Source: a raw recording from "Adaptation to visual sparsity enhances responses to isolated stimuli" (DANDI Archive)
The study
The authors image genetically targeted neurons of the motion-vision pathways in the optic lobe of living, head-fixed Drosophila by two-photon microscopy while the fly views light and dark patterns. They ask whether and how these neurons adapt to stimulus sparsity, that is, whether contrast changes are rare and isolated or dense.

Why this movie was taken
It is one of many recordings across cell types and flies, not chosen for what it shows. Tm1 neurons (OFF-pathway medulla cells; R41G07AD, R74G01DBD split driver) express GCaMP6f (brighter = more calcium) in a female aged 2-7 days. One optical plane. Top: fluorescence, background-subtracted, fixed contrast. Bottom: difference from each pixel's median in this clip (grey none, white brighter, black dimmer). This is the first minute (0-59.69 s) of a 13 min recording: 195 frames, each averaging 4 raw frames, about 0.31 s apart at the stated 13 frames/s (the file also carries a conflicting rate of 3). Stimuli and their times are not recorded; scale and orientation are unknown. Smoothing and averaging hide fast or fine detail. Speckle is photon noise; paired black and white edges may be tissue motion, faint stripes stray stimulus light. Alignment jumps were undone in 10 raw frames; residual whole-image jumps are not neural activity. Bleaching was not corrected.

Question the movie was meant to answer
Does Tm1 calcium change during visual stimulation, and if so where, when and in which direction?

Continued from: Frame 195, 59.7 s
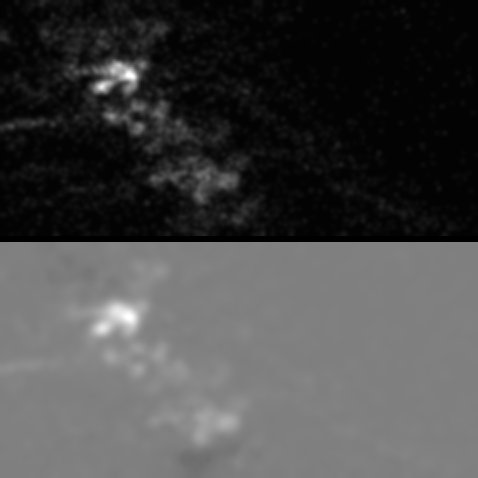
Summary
Tm1 neurons form a retinotopic row of columns. From other work, local darkening depolarizes them through L2, calcium enters, and their lobula terminals drive T5 dendrites [PMC6338461]. Here the row begins dim and slightly displaced (0 s), and irregular rises follow, led by the lower cluster. From about 4.5 to 17.5 s Tm1 calcium cycles every 2.0 s, each cycle passing from the lowest to the uppermost arbors in about 0.5 s. The row is then quiet from 19.4 to 25.8 s, apart from a rise at 21.5–22.8 s, mainly in the lowest arbors. Four isolated sweeps follow: down the row at 26.5–28.0 s, up at 37.5–38.8 s, up at 45.2–45.8 s and down at 56.0–56.6 s. The first two take about 1.1 s to cross the row and the last two about 0.5–0.7 s. Between them single groups respond, as in the lowest arbors at 32.0, 51.4 and 53.2 s. The last strong activity stays in the upper columns at 57.8–59.7 s. Dark edges or bars crossing the visual field probably drive the rhythm and sweeps, with calcium clearance and GCaMP6f decay shaping each fall. Responses remain strong late in the minute, so there is no obvious run-down.

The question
Yes, Tm1 calcium changes, mostly as strong transient rises in arbors of particular columns, and more weakly in axon-like neurites. The lower cluster at 27.7 s, the middle and upper-middle arbors at 38.5 s and the uppermost arbors at 38.8 s show this best, against the quieter row at 24 s. Peaks moving between groups make whole-tissue motion an inadequate explanation. Two things tie the activity to vision. During the 2 s rhythm, photon noise in the empty field, a rough gauge of stray stimulus light, falls as Tm1 calcium rises; in a recording of ON-pathway Mi1 cells the two rise together. Tm1 cells of another fly show the same early rhythm and then sweeps in the same order of directions (down, up, up, down) at similar times. This favours a shared visual stimulus and OFF responses, but the light gauge is indirect and hardly changes during the first three sweeps, which suits a dark feature crossing a bright screen. Decreases below the median are small, reach the level of the lulls, and need not lie below resting calcium, so inhibition is not shown. Latency and adaptation to sparsity cannot be measured without recorded stimulus times.

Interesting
1. The same columns are recruited in opposite orders (26.5–28.0 s down, 37.5–38.8 s up), and respond strongly both ways. Tm1 may report local darkening whatever the motion direction, leaving direction to T5. The orders are clear; the cause is likely. Moving edges in known directions and shuffled flashes would test it.

2. The lower cluster rises about three times higher above its median in the four isolated sweeps than in the 2 s rhythm, while the uppermost arbors respond about equally to both. Stronger responses to rare events, the idea behind the study, could contribute, but different contrast, background light or receptive-field position could do the same; confidence is low. The same bar shown at short and long intervals on one background would test it.

3. Neurites often brighten with nearby arbors, but their order varies: one leads the lower cluster at 27.4 s and follows it at 38.2 s. The lowest arbors peak at 43.7, 51.4 and 53.2 s with dim neurites. The neurites may belong to columns outside the plane, which a moving edge reaches earlier or later depending on its direction; focus shifts are also possible. Sparse single-cell labelling, a calcium-insensitive co-label and fast volumetric imaging would tell.

4. The upper group responds strongly at 56.3 s and again at 57.8–59.4 s, outlasting most other responses, after the screen probably went darker at about 57 s. At 17.2–20.6 s, by contrast, an apparently dark, steady screen left the row silent. Repeated stimuli, local dark features or slow calcium clearance could explain the difference; confidence in any one is low. Dark steps of varied duration and spacing, with voltage imaging, would separate them.

